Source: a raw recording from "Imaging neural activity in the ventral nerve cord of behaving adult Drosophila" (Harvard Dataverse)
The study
The authors open the dorsal thorax of adult flies so that neurons of the ventral nerve cord and neck connective can be imaged by two-photon microscopy while the tethered animal moves its legs on an air-supported ball.

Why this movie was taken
It is one of many trials collected to learn when Moonwalker Descending Neurons, which run from brain to nerve cord, are naturally active. Left: x-z cross-section of the neck connective (MDN > GCaMP6s; tdTomato), vertical being depth; cyan is GCaMP6s (calcium), red is activity-independent tdTomato, white is both. Cyan rising relative to red reports calcium; shared changes suggest tissue motion, which is not corrected. Spots are not individually identified, may include other axons, and left/right is unrecorded. 0.123 µm/px horizontally; depth scale unknown. Right: simultaneous infrared side view; yellow is a computed tint for pixels that moved during each frame. 300 frames, 0.821 s apart, 0-245.4 s; left frames average two scans and are smoothed, right frames are single snapshots, so steps and walking direction are not resolved. No air puff was recorded. No control group; whether this trial entered the published analysis is not stated.

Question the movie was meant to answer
Does calcium in these axons change over the trial, and how does any change relate to the fly's movements?

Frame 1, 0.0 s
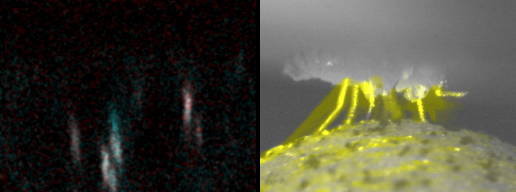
The neck connective carries the axons that link the fly's brain to its leg-controlling ventral nerve cord. Moonwalker Descending Neurons run through it: in other work, two pairs with cell bodies in the brain send axons to leg circuits, and activating them makes flies walk backward. When such an axon spikes, calcium entering through voltage-gated channels binds GCaMP6s and brightens it, then fades over roughly a second or more, so this reporter follows bursts rather than single spikes. tdTomato marks the same axons regardless of activity. The trial asks whether these axons become active spontaneously as the animal moves, with no air puff recorded.

At the start the fly is already active: several legs and the ball surface carry the motion tint, so the limbs are probably driving the ball, though walking direction cannot be read. In the connective, a few axon profiles stand out, stretched in depth probably by the optics. Most show GCaMP6s and tdTomato together, while the upper part of the central cluster is GCaMP6s-rich and one lateral profile leans toward tdTomato. That central excess could be raised calcium, or simply uneven expression of the two proteins or another axon, and a single frame supplies no baseline to decide.

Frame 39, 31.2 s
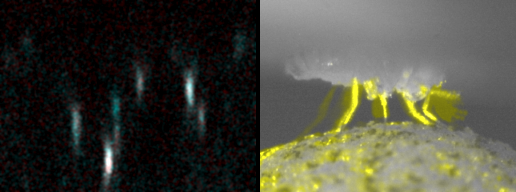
Axons on both sides of the connective go through calcium changes together. Near 5 s the two main lateral profiles are rich in GCaMP6s, by 16 to 26 s tdTomato dominates both, and at 31.2 s GCaMP6s has risen again. Because the balance between the reporters changes, tissue motion alone is a poor explanation; the axons probably fire in bursts and then quieten. The matching swings fit bilateral Moonwalker neurons driven by shared input, though these profiles are not identified. The lateral lean toward tdTomato at the start now looks like a low-calcium state, while the upper central profile stays GCaMP6s-rich throughout, favouring uneven expression or a different axon. A fainter profile between them brightens in both reporters at 31.2 s, more like a positional shift.

The legs keep moving, and ball motion is strong both when lateral calcium is high (5 s) and low (16 s), but weaker at 31.2 s when calcium is up. Calcium therefore does not simply track how much the fly moves; whether it follows direction cannot be read here.

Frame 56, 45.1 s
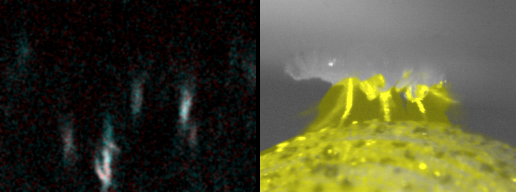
The fly stops and restarts during this interval, and its lateral axons are already above their low-calcium state when it stops. The rise seen at 31.2 s fades only in part by 35.3 s, as the legs settle; the fly then holds one posture on a still ball from 36.1 to 41.0 s. During the pause one lateral axon climbs again, to a brief peak at 37.8 s, while its opposite number keeps a modest GCaMP6s excess. Both sink to about balance by 41.9 s, just as movement resumes. Ongoing stepping is therefore not needed for raised calcium, but standing brings only a modest response here.

A second, shared burst comes as the fly sets off. Both axons turn GCaMP6s-rich at 43.5 and 44.3 s while the legs drive the ball strongly, then fade. At 45.1 s one is already near balance and the other still richer in GCaMP6s, so the two sides share the event but differ in size or decay. Restarting, or an action made at restart, could recruit these axons; partly shared input is the simplest account.

Movement probably also pulls on the connective: profiles double at 33.7 s and the central cluster bends at 45.1 s, but they stay compact during the pause. The central brightening at rest could thus be partly steadier tissue.

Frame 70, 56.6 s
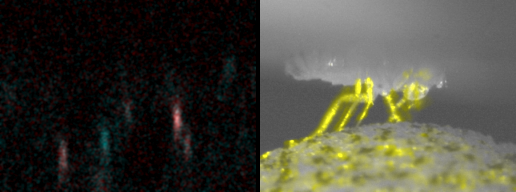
The lateral axons return to a low-calcium state and mostly stay there through about ten seconds of sustained leg movement, so vigorous stepping alone does not drive them. Both lean slightly toward tdTomato by 46.0 to 46.8 s and clearly by 48.4 s, fitting the end of the burst that accompanied the restart. The legs change posture and the ball keeps moving strongly to 55.8 s. Near 53 to 54 s both drift part of the way back toward balance, one of them by more, but neither becomes GCaMP6s-rich; this is at most a weak burst.

At 56.6 s the fly is probably slowing or changing what it does: ball motion falls sharply and several legs angle the same way. The lateral axons show no calcium rise at this point. The connective shifts along the depth axis and sideways as a unit, and the lower central profile nearly vanishes in both reporters, which suggests displacement out of view rather than silencing. The neighbouring profile remains GCaMP6s-rich, again favouring uneven expression or another axon.

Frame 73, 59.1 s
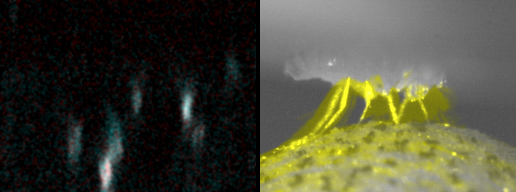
Both main lateral axons gain calcium together as the fly resumes vigorous leg movement. They still lean toward tdTomato at 57.5 s, when the legs have changed posture and ball motion has surged. One shifts toward GCaMP6s at 58.3 s, as ball motion peaks, and both are GCaMP6s-rich by 59.1 s. This supports partly shared input, probably bursts in both axons. The visible rise follows the movement surge, but GCaMP6s lags spiking and frames are 0.8 s apart, so which began first is unclear. Since ten seconds of stepping earlier brought no such rise, a change in behaviour, perhaps in direction, is a better candidate than movement itself, though direction cannot be read.

The fly's apparent slowing at 56.6 s was only a brief lull. The connective jolts at 57.5 s, doubling the lateral profiles, and the lower central profile returns in both reporters, supporting displacement rather than silencing. Displacement alone would not explain the lateral axons' changed reporter balance.

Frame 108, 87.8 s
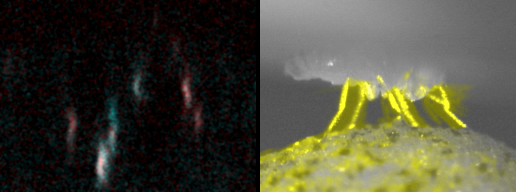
The paired lateral burst peaks, then ends while the fly keeps stepping. Both axons gain more calcium until about 60 to 62 s, fall to near balance or just below by 63 to 64 s, and lean clearly toward tdTomato by 66.5 s. This decline over two to three seconds fits the end of a shared burst, probably as calcium is pumped out and GCaMP6s releases it.

The quiet that follows is not complete. One lateral axon reaches balance for about a second at 70.6 s and rises part way again near 84.5 s, while its opposite number stays low. These are probably small one-sided responses, though motion doubles the profile at 70.6 s. Neither axon becomes GCaMP6s-rich.

The ball moves strongly at 68.9 and 78.0 s without raised lateral calcium. This weakens the idea that the earlier movement surge itself drove the axons; a specific action, perhaps a change of direction, remains possible but unread. By 87.8 s the legs are drawn into steeper, similarly angled postures and the connective has shifted along the depth axis, with no paired rise.

The upper central profile stays GCaMP6s-rich throughout. A faint GCaMP6s-rich profile at the far lateral edge is lost by 78.0 s, but has too little tdTomato to separate falling calcium from displacement.

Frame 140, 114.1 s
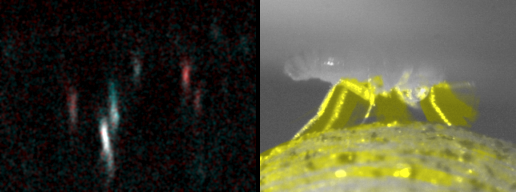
The lateral axons remain in their low-calcium state while the fly moves its legs in a stop-and-start way. One or other edges toward balance near 90 to 91 s, but neither becomes GCaMP6s-rich at any point from 87.8 to 114.1 s, so about 50 s have passed without a paired burst. The legs take up varied postures. Ball motion is weaker at 91.9 and 105.1 s, almost ceases for one frame at 99.3 s and is weak again near 109 and 112 s, then is strong at 114.1 s, where streaked ball texture suggests fast rotation. Neither the lulls nor the faster drive brings a lateral rise, strengthening the case that these axons are not general stepping or speed signals; a momentary halt does not recruit them either. Their silence would fit neurons reserved for particular actions, such as backward walking, but direction remains unread.

A faint GCaMP6s-rich profile appears beyond one lateral axon from 91.9 to 101.0 s, then weakens; with so little tdTomato, calcium change and displacement cannot be separated. The lower central profile dims at 91.9 s and recovers in both reporters, more like tissue movement than activity.

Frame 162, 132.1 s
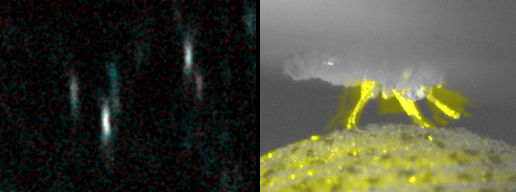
Both main lateral axons gain calcium together again, ending a little over a minute without a paired burst. They lean toward tdTomato through 119.8 s. At 122.3 and 123.1 s one of them alone becomes slightly GCaMP6s-rich while its opposite number stays low, a small one-sided burst that is gone by 124.7 s. Both lean toward tdTomato again at 126.4 and 128.9 s, reach about balance at 131.3 s, and are GCaMP6s-rich by 132.1 s. The smaller profile beside one axon moves less and still leans toward tdTomato. The central profiles show no matching change in balance, so the rise is hard to blame on displacement or a general optical change. Partly shared input with unequal responses remains likely.

The fly drives the ball strongly for most of the interval without a paired rise. As the rise begins, leg motion weakens and the legs change posture, so the axons probably respond around a behavioural transition rather than to vigorous stepping. Whether that is a pause, turn or backward step cannot be read. The lower central profile fades and recovers in both reporters, again fitting tissue movement.

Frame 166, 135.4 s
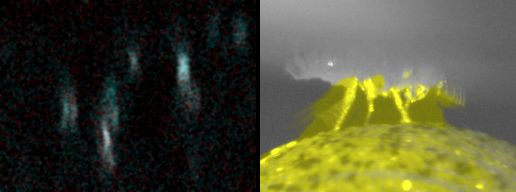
The paired lateral burst builds for about two seconds beyond its first clear sign at 132.1 s. One axon becomes steadily richer in GCaMP6s. The other is nearly balanced at 133.0 s, then joins strongly at 133.8 and 134.6 s, so both probably receive repeated spikes' worth of calcium, with partly shared but unequal drive. By 135.4 s the first remains GCaMP6s-rich, while the second is more balanced, perhaps already recovering, though motion blurs and doubles it.

The fly moves in stops and starts: ball motion is weak at 133.0 and 134.6 s, stronger at 133.8 s, and intense with wide leg sweeps at 135.4 s. Calcium is already high before that last surge, so the surge cannot have caused the rise; it could belong to the same behavioural transition, but direction remains unread.

The smaller neighbouring profile joins too, passing from tdTomato-leaning to modestly GCaMP6s-rich at 133.8 and 134.6 s. The lower central profile shows no similar shift, arguing against a general optical change; its dimming in both reporters again fits displacement.

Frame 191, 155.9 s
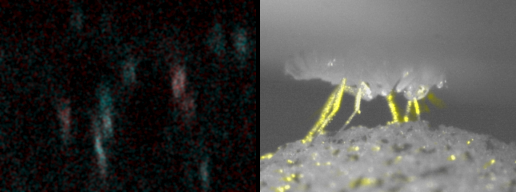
The paired lateral burst ends within about three seconds, and both axons return to their low-calcium state. The axon most GCaMP6s-rich at 135.4 s already leans slightly toward tdTomato at 138.7 s, as does its opposite number; the lean is clearer by 142.0 s, and no further paired burst follows up to 154 s. Such a fall fits spiking having stopped soon after 135.4 s, with calcium cleared and GCaMP6s decaying.

The fly keeps driving the ball until about 154 s, so the movement surge at 135.4 s outlasts the burst. It then stops: ball motion slackens at 155.1 s, and by 155.9 s the ball is almost still and the legs show only slight motion. Both axons still lean toward tdTomato at 155.9 s, but by less than at 154.3 s, one of them clearly so. Calcium has probably begun to rise just as the fly slows, rather than being untouched by slowing.

The lower central profile brightens at 152.7 s and dims at 155.9 s in both reporters, probably from displacement. A deep, GCaMP6s-rich lateral profile appears by 152.7 s, but its scant tdTomato leaves activity and displacement inseparable.

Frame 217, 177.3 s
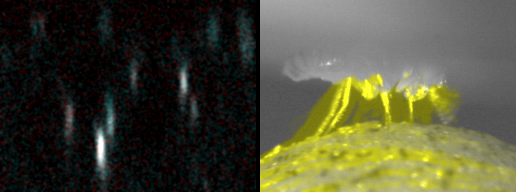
Both main lateral axons hold raised calcium for many seconds while the fly stands still, the clearest and longest paired response so far. Both reach about balance at 156.8 s, the first fully still frame, and climb to a maximum around 161 to 165 s, when GCaMP6s relative to tdTomato is about four times the low-state value. They are still high at 166.6 s. Earlier bursts faded in two to three seconds, so spiking probably continues or repeats. The smaller neighbour joins with a similar gain while the central profiles keep their balance, suggesting input shared by the lateral group.

The drive then wanes before visible movement returns. By 169.9 s much of the excess has gone, at 174.0 s both axons are only modestly GCaMP6s-rich, and they reach balance near 176 s as the legs begin to move, although posture and ball are unchanged until then. Stillness alone therefore does not fix their activity; they may carry a stopping command, sensory input or a walking drive held in check. Vigorous movement at 177.3 s brings no new rise.

The much smaller response in the pause at 36 to 41 s shows that pauses differ. The lower central profile brightens in both reporters, as expected from displacement.

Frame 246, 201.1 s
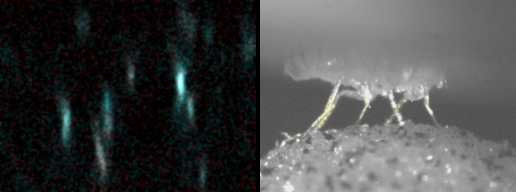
Both main lateral axons enter another high-calcium state, and this time calcium rises before the fly has stopped. One is nearly balanced at 177.3 s, probably with residual calcium, but both lean toward tdTomato from 181.4 to 195.3 s as the legs drive the ball strongly, apart from one axon's brief approach to balance at 187.1 s. Ball motion begins to slacken near 197 s. One axon passes balance at 197.8 s, and both are clearly GCaMP6s-rich by 199.4 s while legs and ball are still moving. Only at 201.1 s are ball and legs almost still, with both axons strongly GCaMP6s-rich. Calcium therefore leads the complete stop by about three seconds, and GCaMP6s lag means spiking began earlier still.

The smaller neighbour joins again, while the lower central profile is dimmer in both reporters, so a general brightness gain or steadier tissue cannot explain the rise.

A rise that precedes standing argues against sensory feedback from standing as its trigger and fits a command issued as walking winds down, although the 59.1 s rise during movement is an exception. In other work, adult Moonwalker neurons contact Pair1 neurons, whose activation arrests forward walking (PMC8298091), so a stopping role is plausible. A brief backward step before the halt is equally possible.

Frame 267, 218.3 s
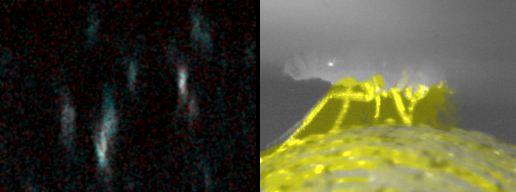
Both main lateral axons hold high calcium for about ten seconds while the fly stands almost motionless, repeating the long response to the previous pause. They stay strongly GCaMP6s-rich from 201.1 to about 211 s, at four to five times their low-state balance, too long for decay after one burst, so spiking probably continues or repeats. The smaller neighbour follows them, as shared input would predict.

The drive then wanes before the fly sets off. Both axons lose GCaMP6s from about 212 s, are still modestly GCaMP6s-rich at 215.0 s, and near balance at 216.7 s, while the legs keep their stance and show only slight motion from 213 s. By 218.3 s the legs and ball move vigorously and both axons sit at about balance. Declining before vigorous movement in two pauses suggests that the end of this activity could help release walking, but adaptation or a common upstream command would look the same.

The lower central profile brightens in both reporters as the lateral axons fade, arguing against a general optical loss. One lateral profile is also dim and blurred at 218.3 s, so displacement probably adds to its loss of brightness.

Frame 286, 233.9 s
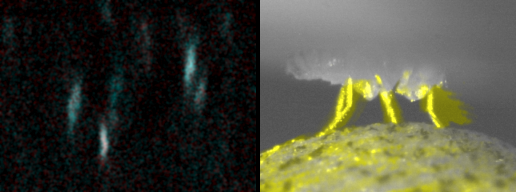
Both main lateral axons gain calcium again as the fly's movement slackens, after being mostly quiet through about 13 s of stepping. They lean slightly toward tdTomato around 220 to 224 s and again at 230.6 to 232.3 s, while the legs sweep widely and usually drive the ball hard. Between these, both edge just past balance at 225.7 to 228.2 s, a small shared rise that the smaller neighbour does not follow. By 233.1 s both are GCaMP6s-rich and by 233.9 s strongly so, and the smaller neighbour brightens with them, as expected from shared input.

This time the legs are still moving, though over shorter arcs, and ball motion weakens from 232.3 s without ceasing. The axons probably begin firing at a change in walking, so standing is not needed, which fits a stopping-related or transition command. A brief change of direction within this slackening would not be resolved.

The upper central profile fades as the lateral axons brighten, arguing against a general GCaMP6s gain. The whole connective shifts along the depth axis at the same moment and other central profiles dim in both reporters, so its fade is probably displacement.

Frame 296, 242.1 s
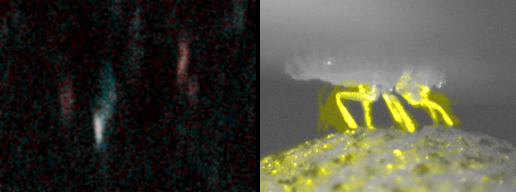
Both main lateral axons finish a short burst and return to their low-calcium state while the fly keeps walking. They stay GCaMP6s-rich through 236.4 s, are mixed by 238.0 s, and lean toward tdTomato from 239.7 s, clearly so by 242.1 s. Spiking probably ceased near 236 to 237 s, with the reporter decaying over the next few seconds. The smaller neighbour falls with them, again as shared input would predict, while the lower central profile brightens in both reporters, so bleaching or a general optical loss is unlikely.

The fly never visibly stops: its legs move in every view and drive the ball strongly at 235.6 s, when calcium is still high. Like the rise at 59.1 s, this burst occurs during movement, so standing is not required. A command for a particular action, such as a brief turn or backward step, could explain both these short bursts and the long responses during pauses, but direction remains unread.

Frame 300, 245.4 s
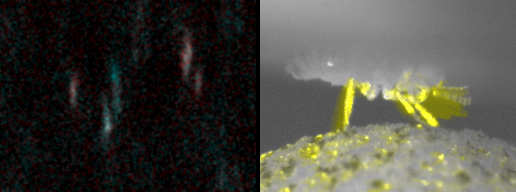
Both main lateral axons stay in their low-calcium state as the trial ends, with at most a slight drift toward balance in the last two views, too small to call a new burst. The fly keeps moving its legs, but in stops and starts: the ball is almost still at 242.9 s, moves more at 243.8 s, slows at 244.6 s and picks up again at 245.4 s, while a leg at one end of the body sweeps through the air. These lulls bring no clear rise, so a momentary slowing is probably not enough to recruit the axons, although a delayed response could fall after the recording.

The lower central profile brightens in both reporters, then dims as the connective shifts at 245.4 s, again fitting displacement.

Over the whole trial, lateral calcium does change, often on both sides together. It is highest during the two long pauses, but also rises in short bursts during movement, so it tracks neither stepping nor stillness alone. Stopping or a particular manoeuvre remains plausible; backward walking cannot be tested here.

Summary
Descending axons carry brain commands through the neck connective to leg circuits. Spiking admits calcium, which brightens GCaMP6s relative to tdTomato. The two main lateral axons, unidentified but candidate Moonwalker neurons, alternated between low- and high-calcium states, and largely together (correlation between their reporter balances about 0.9). Paired bursts came at about 2–10, 31–32, 43.5–44.3, 59–62, 132–136 and 233–237 s, all with the legs moving; those followed closely faded within a few seconds. Two long responses, about 158–174 and 199–216 s, accompanied standing and reached roughly four times the low-state balance; they lasted too long for decay after one burst, so spiking probably continued or repeated. No paired burst occurred between about 64 and 131 s of mostly vigorous stepping, though one axon rose briefly alone. A smaller neighbouring axon joined most paired rises, suggesting shared drive, while the central profiles kept their reporter balance. The connective also shifted as the animal moved, but displacement alone cannot readily explain repeated, selective changes in reporter balance.

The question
The movie answers partly. Calcium clearly does change: both lateral axons lean toward tdTomato at 0.0 and 245.4 s, but are GCaMP6s-rich at 59.1 and 201.1 s. The relation to movement is less certain. The strongest responses accompany the two long pauses. Before the second, calcium rose about three seconds before the fly had fully stopped; at the first, the rise began as it slowed. Yet the pause at 36–41 s brought only a modest rise and the near-halt at 99.3 s none. Outside the two long pauses, ball motion and lateral calcium are essentially uncorrelated. Another trial of the same fly agrees: some pauses come with high calcium, but others, including one of about five seconds, do not. The axons therefore report neither movement nor stillness alone. A role in stopping or a particular manoeuvre is plausible. Walking direction, causation and Moonwalker identity remain unresolved.

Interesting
1. Lateral calcium wanes before vigorous walking resumes in both long pauses (from about 166 and 212 s, with movement at 176.5 and 217.5 s), and in the second it rises before the stop is complete. Falling drive might release walking, or the neurons might adapt. Confidence is high for the order, low for the cause. Faster imaging with leg tracking, plus brief silencing or prolonged activation during pauses, would test this.

2. The two sides sometimes respond unequally: one axon rises alone at 122.3–123.1 s and probably at 70.6 s. This could reflect turning or unequal input; in other work, activating Moonwalker neurons on one side makes backward-walking flies turn (cited in PMC13001486). Confidence is low to moderate, because these events are small and motion blurs some profiles. Motion-corrected ratios compared with ball rotation over many trials would tell.

3. The smaller profile beside one lateral axon rises with it in most paired events, giving three covarying profiles. It could be the second Moonwalker axon on that side, since two pairs exist and the four cells can fire synchronously through gap junctions (PMC13001486), or another commonly driven cell. The central profiles do not covary, so they are more likely other axons. Confidence is high for co-variation, low for identity. Single-cell labelling and tracing, then paired recordings, would test it.

